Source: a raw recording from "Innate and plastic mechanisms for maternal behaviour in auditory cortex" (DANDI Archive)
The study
Mouse pups away from the nest emit ultrasonic distress calls, and virgin females can learn to retrieve them while co-housed with a mother and litter. The authors imaged excitatory or inhibitory neurons in female auditory cortex during tones, pup calls and altered calls, to ask how much of the cortex's sensitivity to calls is innate and how experience and oxytocin shape it.

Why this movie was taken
It is one of many recordings, not chosen for what it shows, and may be uneventful. Mouse NV28 (C57BL/6) is a pup-naive virgin at baseline, before co-housing. Two-photon imaging in vivo shows a calcium indicator (type not recorded) in inhibitory neurons; a cell brightens as calcium rises with firing. Pitch-shifted versions of a pup call were played (the label suggests call 61f, listed as a prototype), but sound times are not stored. One grey panel, 230 frames about 0.26 s apart, 0 to 58.62 s, cut from raw frames 511-744 of 980. Each frame is a 5-frame (1.3 s) running mean with 1.1 px smoothing, so brief events are blurred; flickering grain is photon noise. Contrast is fixed; motion and bleaching are uncorrected. Scale and orientation are not recorded.

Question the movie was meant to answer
Do inhibitory neurons in a naive female change brightness while pitch-shifted pup calls are played, and if so which cells and when?

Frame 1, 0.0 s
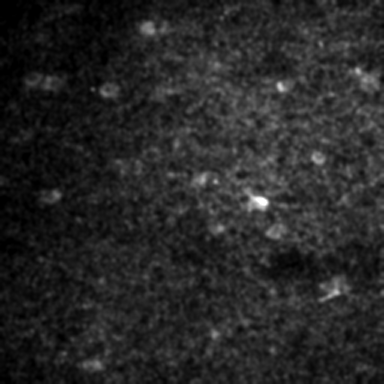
Inhibitory interneurons are a minority in mouse auditory cortex, roughly a fifth or fewer of its neurons in other work. They release GABA onto excitatory cells and each other, setting how strongly, how selectively and when the cortex responds to sound. When they fire, calcium enters through voltage-gated channels and binds the indicator, so a responding soma should brighten quickly and fade over a second or so, more slowly here because of the averaging. The experiment asks whether these cells in a pup-naive female already respond to a pup call, and whether shifting its pitch matters.

About fifteen labelled somata lie scattered through a dim mesh of neuropil, as expected for a sparse class. Several are rings, because the indicator fills the cytoplasm but is largely kept out of the nucleus; these cells look healthy and fairly quiet. One central neuron far outshines the rest and shows a stubby dendrite. It could be firing, but strong expression or an indicator-filled nucleus would look the same, and one frame cannot separate these. A second neuron, beyond the dark gap that is probably a blood vessel, also shows a process. This frame therefore gives a reference brightness for each cell, not evidence of a response to sound.

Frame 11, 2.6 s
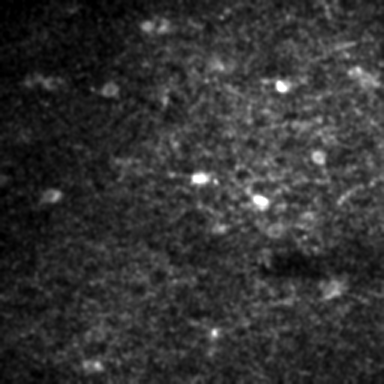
At least three inhibitory neurons raise their calcium almost together, probably because shared input drove them to fire. The neuron beside the brightest cell goes from barely visible to intense within about half a second, along with a long process and a finer branch. A second soma, higher in the same region, brightens as quickly, and a ring-shaped neighbour climbs more modestly; all three peak around 1.0-1.5 s. The neuron beyond the vessel gains nearly half its brightness too, then fades by 2.6 s along with the first cell's process, as falling calcium could produce. The brightest neuron's saturated core also enlarges, so it may have joined in.

In other recordings made with this call protocol, in this mouse and another, the field usually brightens at the same point of every 40 raw frames (10.2 s). Carried over to this clip, that schedule puts a sound near 2 s. These neurons rose before then, so spontaneous activity or arousal is the likelier cause. The neuropil and fine neurites, in contrast, brighten between 2.0 and 2.6 s, when a call response would be expected; a change of focus could contribute.

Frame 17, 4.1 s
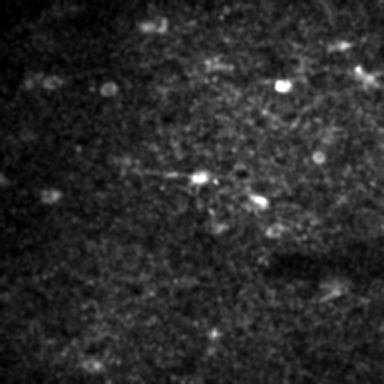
The neuropil, the mesh of inhibitory dendrites and axons, probably responds to a call. Its signal peaks near 3.1 s, about a third above its level at 2.0 s, and is back down by 4.1 s. The curved neurite near the edge of the field and a compact soma far below the vessel level rise and fall with it; that soma nearly doubles. The timing fits the presentation expected near 2 s, and the cell bodies and unlabelled gaps keep their places. Calcium in fine processes therefore explains the change better than a depth shift, although sounds can trigger small body twitches in other mice (PMC13326863), and a slight one here cannot be excluded. Synaptic input could raise this calcium without somatic spikes.

The neurons recruited earlier follow another course. The long-process neuron and the higher soma dip until about 3.3-3.6 s, then rise again as the neuropil falls, and the long-process neuron regains its process by 4.1 s. A second bout is probably starting, perhaps as a delayed answer to the sound. The ring-shaped cell instead fades from about 3.1 s, so the three do not share all their drive.

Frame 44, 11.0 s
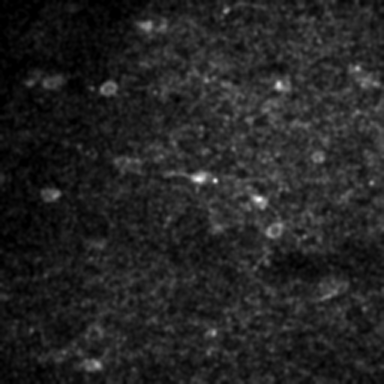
The recruited inhibitory neurons finish a second bout and lower their calcium, but not together, which suggests that their firing ended at different times. The long-process neuron and the higher soma climb to a second peak near 4.9-5.1 s, after the neuropil response has passed, then drop sharply by 6.4 s. The higher soma keeps fading until about 9.7 s, when a dimmer, uneven soma remains. The ring-shaped cell stays bright or climbs slightly to about 7.7-8.4 s, then fades by 9.7 s. A depth change alone would not easily produce this late peak, so these cells probably receive partly different drive or differ in how long they fire.

One cell of the touching pair at the upper edge has its own transient: it brightens by about 40% between 4.1 and 5.1 s and is back by 6.1 s while its neighbour changes little, so it probably fired a brief bout.

The brightest neuron falls below the display ceiling in step with the first two cells, so some of its earlier brightness was probably calcium. The long-process neuron is dimmest near 8.7 s, then partly rebrightens by 11.0 s; modest firing or refocusing could explain that. No new call is due in this interval.

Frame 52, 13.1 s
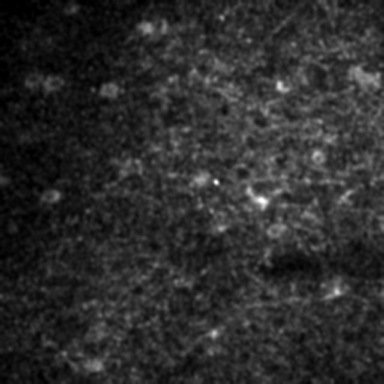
The brain probably moves just as the next call is due, and then the neuropil begins to respond. Between 11.3 and 12.3 s the long-process neuron loses about a third of its brightness and its process, while quiet ring cells, including the one near the vessel, soften too. The cells also slide sideways together by roughly a tenth of a soma's width. Shared loss with a shared slide fits movement better than several neurons falling silent together.

From about 12.5 s the neuropil brightens, reaching roughly a quarter above its earlier level by 13.1 s, and fine neurites stand out around dark, soma-sized gaps. The gaps are probably unlabelled cell bodies, many likely excitatory, with some vessels. The brightest neuron now shows branching dendrites, and a long neurite appears to lead toward the neuron beyond the vessel. The schedule that fitted the rise near 3 s puts a sound near 12 s, so call-driven calcium in these dendrites and axons is the likelier main cause. Movement may still have exposed some of the branches, and it began before the neuropil changed.

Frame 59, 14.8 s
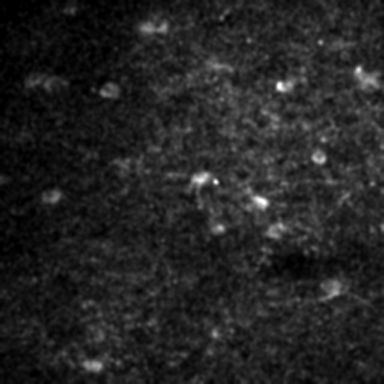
The long-process neuron probably fires again just after the expected call, and several other inhibitory neurons brighten with it. Between 13.1 and about 14 s the long-process soma gains some 60%, with its process and descending branch visible. The higher soma and the neuron beyond the vessel gain a fifth to a third, and the ring-shaped cell less. The sideways slide had largely reversed by 13.6 s, so refocusing may help to restore these cells, but the long-process neuron overshoots its level before the movement. It peaks near 14.1 s, when the neuropil is already falling, so spill-over from the neuropil cannot explain it. The joint rise suggests shared, sound-driven input, with call-triggered arousal as an alternative.

The neuropil peaks near 13.6 s, about a third above its level before the call, and is back by 14.8 s. The brightest neuron's dendrites and the long neurite fade with it, as calcium cleared from fine processes would produce. The compact soma far below the vessel level brightens only modestly this time. A different pitch, recent movement or adaptation could weaken the response, but the movie does not report which pitch was played. Quiet ring cells farther away change little.

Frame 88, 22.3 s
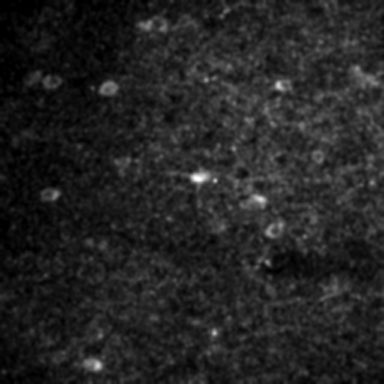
The long-process neuron probably fires two further bouts, the second stronger, and other cells share in the second. A small rise near 15.9 s eases by 17.4 s. The neuron then begins recovering by 18.4 s and reaches the display ceiling by 19.7 s, with its process and descending branch lit. It remains intense to 21.0 s and partly declines by 22.3 s. The neuron beyond the vessel and the neuron at the edge of the active region gain about 40% over the same seconds and fall back with it, while quiet rings and neuropil change little. These three probably share an input.

The higher soma and the ring-shaped cell do not join in: the first settles below its 14.8 s level, and the second dims from about 16 s to a faint but still clear ring by 22.3 s, which favours falling calcium over defocus alone. The active cells therefore seem to split into groups with separate drive. The stronger bout starts more than six seconds after the last expected call and before the next, so spontaneous activity or arousal is a likelier cause than a prompt sound response.

Quiet rings become crisper by 22.3 s, so depth still drifts slightly; that need not mean firing.

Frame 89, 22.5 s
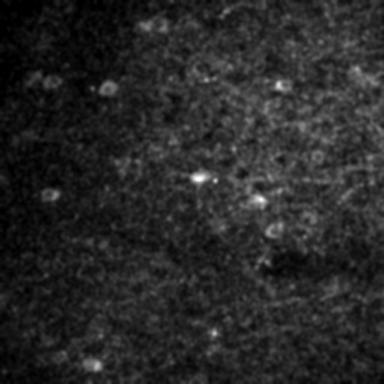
The neuropil probably begins another call response. Its signal rises by about 15% within 0.26 s, just when the 10.2 s schedule predicts a presentation, about ten seconds after the last one. Fine neurites emerge around the brightest neuron: horizontal strands, a short oblique segment farther out, and a thin process beside its soma. Successive averages share most of their raw frames, so the newest raw frame must differ abruptly. A synchronous volley of synaptic input or spikes reaching many inhibitory dendrites and axons would do that. Movement could also, but the cells have hardly shifted sideways.

The somata contribute less at first. The brightest neuron and the neuron at the edge of the active region brighten modestly, and the ring-shaped cell only slightly, while its ring softens against brighter surroundings. The long-process neuron stays bright and is still declining slowly from its recent bout. Fine processes leading the cell bodies is what local synaptic calcium would produce, although the neuropil sums many cells and would reveal a weak shared response sooner than any one soma.

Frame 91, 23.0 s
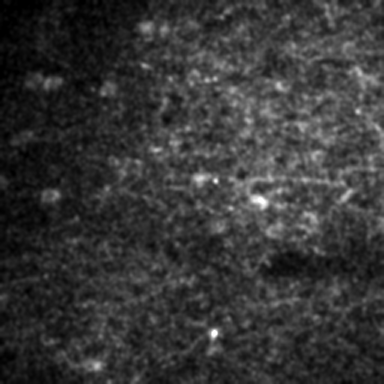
The call response strengthens across the inhibitory neuropil, which by 23.0 s is about 60% brighter than at 22.3 s. A compact soma far below the vessel level nearly doubles from 22.5 to 23.0 s, as it did near 3 s, so it probably fires to these sounds. The brightest neuron also gains, and a thin process now appears to arc from it into the long horizontal strand, which may therefore be its own dendrite or axon. The long neurite again leads toward the neuron beyond the vessel. Much the same neurites lit up near 13 s, as expected if the same branches are driven at each presentation.

The long-process neuron behaves differently: its soma declines steadily through 23.0 s and loses its compact outline. Calcium may simply be clearing from its last bout; inhibition from active neighbours or a small change of plane could add to this. Quiet rings soften against the brighter background. Sounds can trigger brief twitches that engage some auditory cortex neurons in other work (PMC13326863), so part of the response could follow movement rather than hearing itself.

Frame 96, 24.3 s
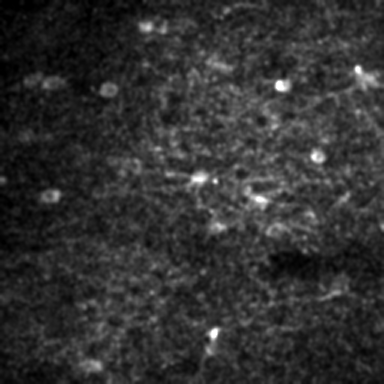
The call response passes its peak in the neuropil while several inhibitory somata begin to rise. The neuropil is brightest near 23.6 s, about 80% above its level before the call, and has lost more than half of that gain by 24.3 s. The compact soma far below the vessel level peaks at about 23.8 s, at roughly two and a half times its level at 22.3 s. A slight sideways slip accompanies the peak, so movement may add to it.

The ring-shaped cell brightens early, with the neuropil, holds level to 24.1 s, then climbs further as a bright ring. A compact soma, probably the earlier higher soma, rises abruptly between 23.8 and 24.1 s. The long-process neuron turns at the same moment, its soma and process re-emerging after falling to 23.8 s. All three are therefore rising while the neuropil dims, about a second and a half after its response began. This lag suggests a delayed drive to these cells, such as slower recurrent excitation or call-triggered arousal, rather than background glow. Refocusing could contribute as the slip reverses.

The neuron at the edge of the active region is also bright, with a long neurite, having risen with the neuropil.

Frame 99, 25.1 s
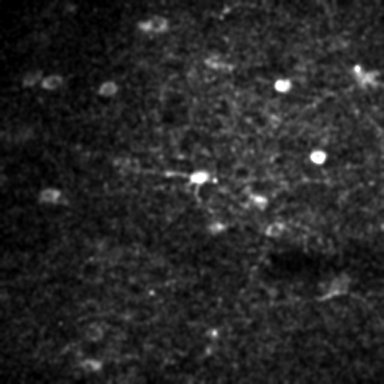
The same three inhibitory neurons that rose together near the start are probably firing together again. The long-process neuron, the higher soma and the ring-shaped cell all climb to or near the display ceiling by 24.8 s and stay there at 25.1 s. The ring-shaped cell gains most, exceeding its earlier peaks, while its dimmer nucleus shrinks to a small spot as the surrounding cytoplasm saturates.

Refocusing cannot easily explain this: the brightest neuron and the neuropil dim, and quiet rings gain little. The long-process neuron's process and descending branch brighten too, consistent with spikes invading its dendrites.

The three peak about 2.5 s after the neuropil response began, so this may be a delayed answer to the call or to arousal it caused; a chance spontaneous event is also possible, since their first joint rise came before a call was due. Repeated co-activation strengthens the case for shared input, and electrical coupling, known between some interneurons (PMC5511827), could help to synchronise them. The compact soma far below the vessel level meanwhile fades with its process, roughly in step with the neuropil, as calcium from its own response clears.

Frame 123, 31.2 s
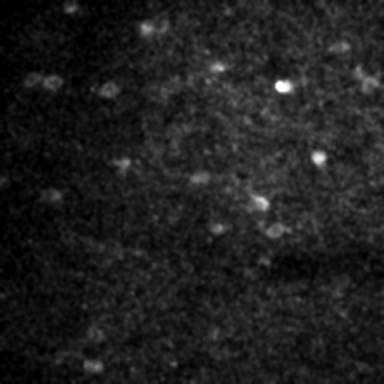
The three co-active inhibitory neurons come off their shared peak over about four seconds, then two fire again without the third. The ring-shaped cell falls from saturation to a faint ring by about 29 s, and the higher soma becomes dimmer and uneven. The long-process neuron declines too, losing its process. This gradual fall suggests waning firing plus slow calcium and indicator decay. One cell of the touching pair at the upper edge brightens again around 26-27 s, while its neighbour does not, as it did near 5 s.

The higher soma turns up at 29.2 s and the ring-shaped cell follows within about half a second; both reach the display ceiling by 30.2 s. Quiet rings and neuropil gain little, so refocusing is a weak explanation. The long-process neuron stays level until 30.2 s and then drops, so this pair shares a drive that it lacks. The rise comes about seven seconds after the last expected call and three before the next, which favours spontaneous activity or arousal over a prompt sound response.

From about 26 s the neuron beyond the vessel and a punctum beside the long-process neuron slowly disappear, so the plane is probably drifting, which confounds the latest declines.

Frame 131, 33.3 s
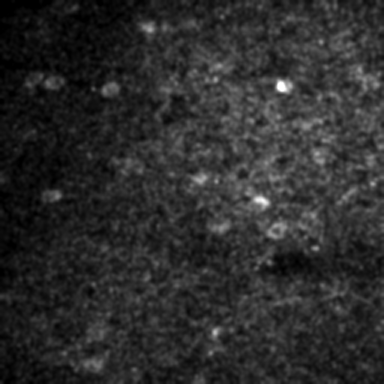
Calcium is probably falling in the ring-shaped inhibitory neuron as its latest bout ends, and a new call response then begins around it. The cell fades in steps from 31.2 s, is a modest soma by 32.3-32.5 s and only a faint ring by 33.3 s. Several other cells dim until about 32 s, and the tissue lies displaced sideways from about 31.5 to 33 s, so movement takes some of this signal. The ring cell's decline is well under way before the neuropil changes.

From about 32.8 s the neuropil brightens, reaching some 40% above its 32.3 s level by 33.3 s. The short oblique neurite, the brightest neuron, the ring near the vessel and a compact soma far below the vessel level rise with it. This is again when the 10.2 s schedule predicts a presentation, so a call response in inhibitory processes is likely, with the returning plane adding to it. The ring near the vessel shows a clear nucleus, which suggests that this cell has not been lost from focus.

The higher soma eases until about 32.3 s, then recovers by 33.3 s, mainly on one side. New firing could do this, though a changed slice through the cell fits the lopsided pattern.

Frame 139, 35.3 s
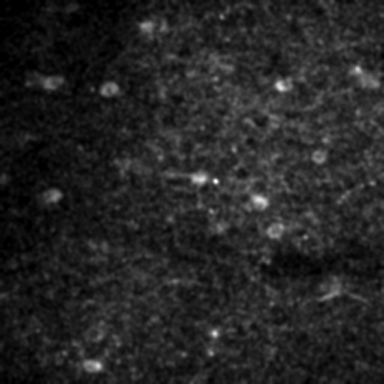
The inhibitory neuropil completes its response to the expected call while the tissue moves back toward its usual position. The neuropil peaks near 33.8 s, almost 60% above its level before the call, and is back near its usual brightness by 35.3 s. The compact soma far below the vessel level peaks near 34.3 s at more than twice its level at 32.3 s, then falls with the neuropil. It brightened in the same way near 3 and 23 s, so it is probably a responsive cell rather than one merely entering the plane.

The long-process neuron jumps between 33.5 and 34.0 s and shows its process by 35.1 s. A punctum beside it, nearly lost since about 30 s, returns at the same moment as the sideways displacement reverses. Refocusing therefore explains much of that jump, and new firing is only possible.

The lopsided soma, probably the higher soma of the earlier trio, loses calcium from about 34.0 s and is an uneven ring around a dim nucleus by 35.3 s. The ring-shaped cell gains a little with the neuropil and then fades, so it is probably quiet: unlike near 25 s, no late joint rise of the trio follows this call.

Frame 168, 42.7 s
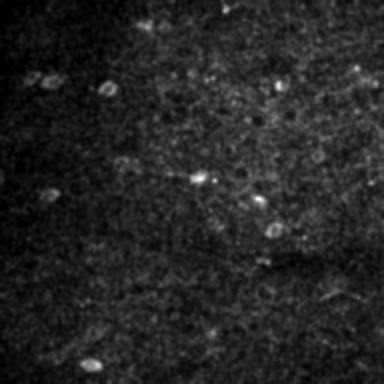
The inhibitory neurons stay mostly below their earlier bouts, and the trio does not fire together again. Instead the long-process neuron and the neuron beyond the vessel probably fire together around 37.9-38.9 s. The first gains about 40% with its process lit, the second about 55%, and the neuron at the edge of the active region rises briefly too. The ring near the vessel, the higher soma and the ring-shaped cell barely change, the neuropil is flat and the tissue does not slide, so a movement is a weak explanation. The same three cells rose together near 20 s, which supports an input that they share and the other two active cells lack.

The long-process neuron dims by 40.7 s and brightens modestly by 42.0 s, alone this time. The higher soma has a small rise near 41.5 s, too slight to call a response. The ring-shaped cell grows fainter by 42.7 s, consistent with low calcium.

No call is expected between about 33 and 43 s, and the neuropil shows no sharp response in that gap. Its quiet here strengthens the link between its larger rises and the sounds, while the 38 s event looks spontaneous or arousal-driven.

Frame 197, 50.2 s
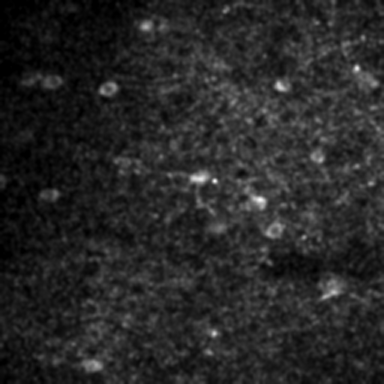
The inhibitory neuropil gives little response to the call expected near 43 s, and the brain moves at about that time. Between 43.5 and 45.6 s the cells slide sideways together by roughly a tenth of a soma's width; the long-process neuron loses its soma and process, and the ring near the vessel blurs. The neuropil rises only slowly, by under a fifth, to about 46 s, without the sharp peak seen at the earlier presentations. Another pitch, or movement itself, could explain this: in other work locomotion suppresses sound-evoked activity in auditory cortex (PMC13326863).

As the slide reverses, the long-process neuron surges to a peak near 47.1 s with its process and descending branch. The neuron beyond the vessel nearly doubles with it, showing soma and processes. The ring-shaped cell, already rising at 45.3 s, becomes a bright ring by 47.6 s, and the higher soma gains modestly. The ring near the vessel recovers without overshooting, so refocusing alone is a poor explanation. The peak falls about four seconds after the expected call, so a late response, arousal after movement or spontaneous firing are all possible. By 50.2 s these cells have mostly declined, but the long-process neuron and the neuron beyond the vessel are turning up again.

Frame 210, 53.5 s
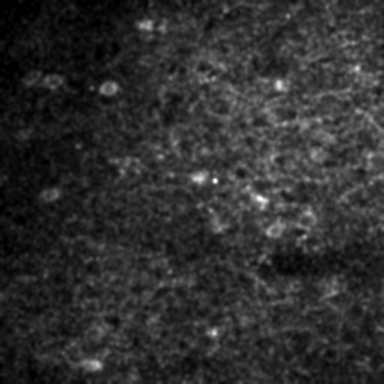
The long-process neuron and the neuron beyond the vessel probably fire together once more, and then the next call response begins. The long-process soma intensifies between 50.2 and 50.7 s, with its process and descending branch, and stays strong to 51.7 s. The neuron beyond the vessel rises over the same second by about 15% and stays up as long. The quiet rings gain little, favouring calcium entry. The ring-shaped cell fades from about 51.2 s, becoming a faint disk, and the higher soma stays flat, so the drive is again limited to one group of cells. It falls between expected calls, so spontaneous activity or arousal is likely.

Both active cells then decline together by 52.7 s with little sideways movement of the tissue, which fits falling calcium at least as well as defocus.

From 53.2 s, when the schedule predicts a presentation, the neuropil brightens, reaching a third above its resting level by 53.5 s. Neurites and unlabelled gaps stand out across the active region, and another ring emerges near the vessel. Call-driven calcium in dendrites and axons is the likelier main cause; a small twitch could add to it.

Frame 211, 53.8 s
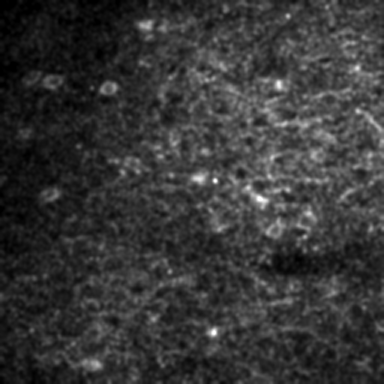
The call response spreads through the inhibitory dendrites and axons, and some somata join it. The horizontal strands beside the brightest neuron, the short oblique segment farther out and the curved neurite near the edge of the field all brighten, and the neuropil as a whole gains about a sixth in 0.26 s. The unlabelled gaps between them stay dark and in place. That is what calcium confined to labelled processes would produce, and a change of plane would be expected to alter the gaps more.

The compact soma far below the vessel level brightens by about 30% in the same step, as at most earlier presentations. The brightest neuron, the neuron at the edge of the active region and the ring-shaped cell gain 10-20%, part of which is brighter surroundings. The long-process neuron hardly changes, and the distant quiet rings change little, so the response is not uniform. Each averaged frame blends several raw frames, which makes the rise look more gradual than it was.

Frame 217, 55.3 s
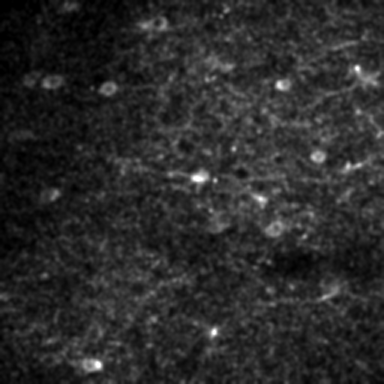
The call response peaks and clears from the neuropil, and the long-process neuron rises only afterwards. The neuropil is brightest near 54.3 s, almost 80% above its level before the call, and most of that gain is gone by 55.3 s. The compact soma far below the vessel level peaks at 54.3-54.5 s at about twice its earlier brightness and then decays more slowly.

The ring-shaped cell rises with the neuropil but stays a bright, rounded soma as the strands fade, so it probably has its own calcium rise. The higher soma brightens early and then eases, while standing out more clearly as its surroundings dim. The long-process neuron climbs from about 54.3 s to 55.3 s, with its process, as the neuropil falls. It lagged the neuropil in the same way near 14 and 25 s, which suggests a slower drive to this cell, perhaps recurrent or arousal-linked. Refocusing is a weaker account, because the tissue moves little until 55.3 s.

The neuron at the edge of the active region reveals its branching base, and another soma lower still also brightens by 55.3 s; distant quiet rings gain modestly and fade with the neuropil.

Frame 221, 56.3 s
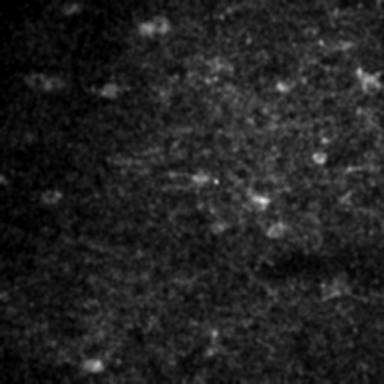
The inhibitory neurons show no clear new firing; the neuropil finishes returning to its level before the call, and the tissue probably moves. The quiet rings farthest from the active region blur together, the long neurite at its edge fades, and the cells slide slightly sideways by 56.3 s. The dimming of the neuropil needs no movement, since it continues the decay of the call response.

The long-process neuron weakens gradually, then drops steeply between 56.1 and 56.3 s. Its process outlasts the soma's brightness and the punctum beside it stays crisp, so the plane is probably cutting the cell differently; falling calcium may add to this. The higher soma shrinks to a bright patch on one side, which is equally ambiguous.

The ring-shaped cell dims less and stays a ring with a clear dark nucleus while its partners fade. Its calcium has probably not fully cleared since the call. The brightest neuron holds nearly steady.

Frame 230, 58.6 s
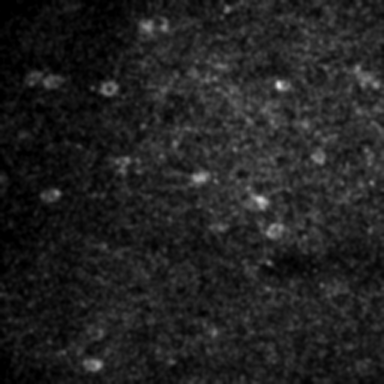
The ring-shaped inhibitory neuron probably loses calcium as the recording ends, while its partners brighten briefly as the tissue settles. It dims from about 57.6 s, becoming a faint soma with little nuclear contrast by 58.6 s. Distant quiet rings and the ring near the vessel sharpen meanwhile, but its own nucleus blurs, so defocus may contribute.

The higher soma brightens from 56.8 s, mainly on one side, peaks around 57.6 s and eases. The long-process soma partly recovers by 57.6 s while its process and punctum fade, supporting the idea that the plane now cuts it differently. New firing is possible in both. The neuron beyond the vessel fades too, as falling calcium or a depth change would produce.

Overall, the inhibitory neuropil and the compact soma far below the vessel rose near 3, 13.6, 23.5, 34 and 54 s, each time just after an expected call, so they probably respond to the calls. The larger flares of individual somata are less regular: some follow a call by two or three seconds, and others, such as those near 20, 30 and 38 s, fall between calls.

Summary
Inhibitory interneurons release GABA onto excitatory cells and each other, shaping when and how selectively auditory cortex responds. When they fire, calcium entry brightens the indicator. Two kinds of activity appear here. First, the neuropil, made of inhibitory dendrites and axons, brightens sharply near 3, 13.6, 23.5, 33.8 and 54.3 s, by about 25-85%, and a compact soma far below the vessel rises with it. These times fit a 10.2 s cycle; near 43 s, when one more was due, there was only a weak, slow rise. Second, several somata flare less regularly. The long-process neuron, the higher soma and the ring-shaped cell rose together at 1.0-1.5 s and 24.8-25.1 s. The higher soma and ring-shaped cell rose without the third near 30 s. The long-process neuron rose with the neuron beyond the vessel near 20, 38, 47 and 51 s. Distant ring cells stayed mostly quiet. Movements near 12, 32, 44 and 56 s dimmed many cells at once and make smaller changes ambiguous.

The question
Yes, probably. Sound times are missing, but three other recordings with this protocol, from this mouse and another, usually brighten at the same point of every 40 raw frames as this one; 19 of 23 marked brightenings in the four recordings fall there. A fixed presentation schedule, near 2, 12, 22, 33, 43 and 53 s here, explains this best. The neuropil and the soma far below responded clearly at five of six presentations, so inhibitory neurons in this naive female do react to these calls. A sound-triggered twitch or arousal could contribute, but large slides near 44 and 56 s brought no sharp neuropil rise, while the rises near 3 and 54 s came with little sliding. The trio's first rise preceded the expected call, and flares near 20, 30 and 38 s fell between calls. Whether pitch matters is not answered, because the order of the versions is unknown.

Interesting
1. The active somata form two loose groups: the higher soma with the ring-shaped cell (correlation 0.75 after subtracting surroundings), and the long-process neuron with the neuron beyond the vessel (0.57). The groups merge near 1-2 s and partly at 25 s. They may differ in subtype, input or electrical coupling. Confidence is moderate in the grouping and low in its cause; subtype labelling and paired recordings would test it.

2. The neuropil leads, and some somata follow one to three seconds later, as near 14, 25 and 55 s. Recurrent excitation or call-triggered arousal could cause the lag. Confidence is moderate for the order and low for the cause. Pupil and whisker tracking with faster, unaveraged imaging would separate these.

3. The response size varies widely, from about 85% near 23.5 s to under 20% after the 43 s presentation, which coincided with movement. Pitch, locomotion or adaptation could explain this. Confidence is low. Sorting trials by pitch and running, with a calcium-independent second fluorophore to correct focus, would test it.

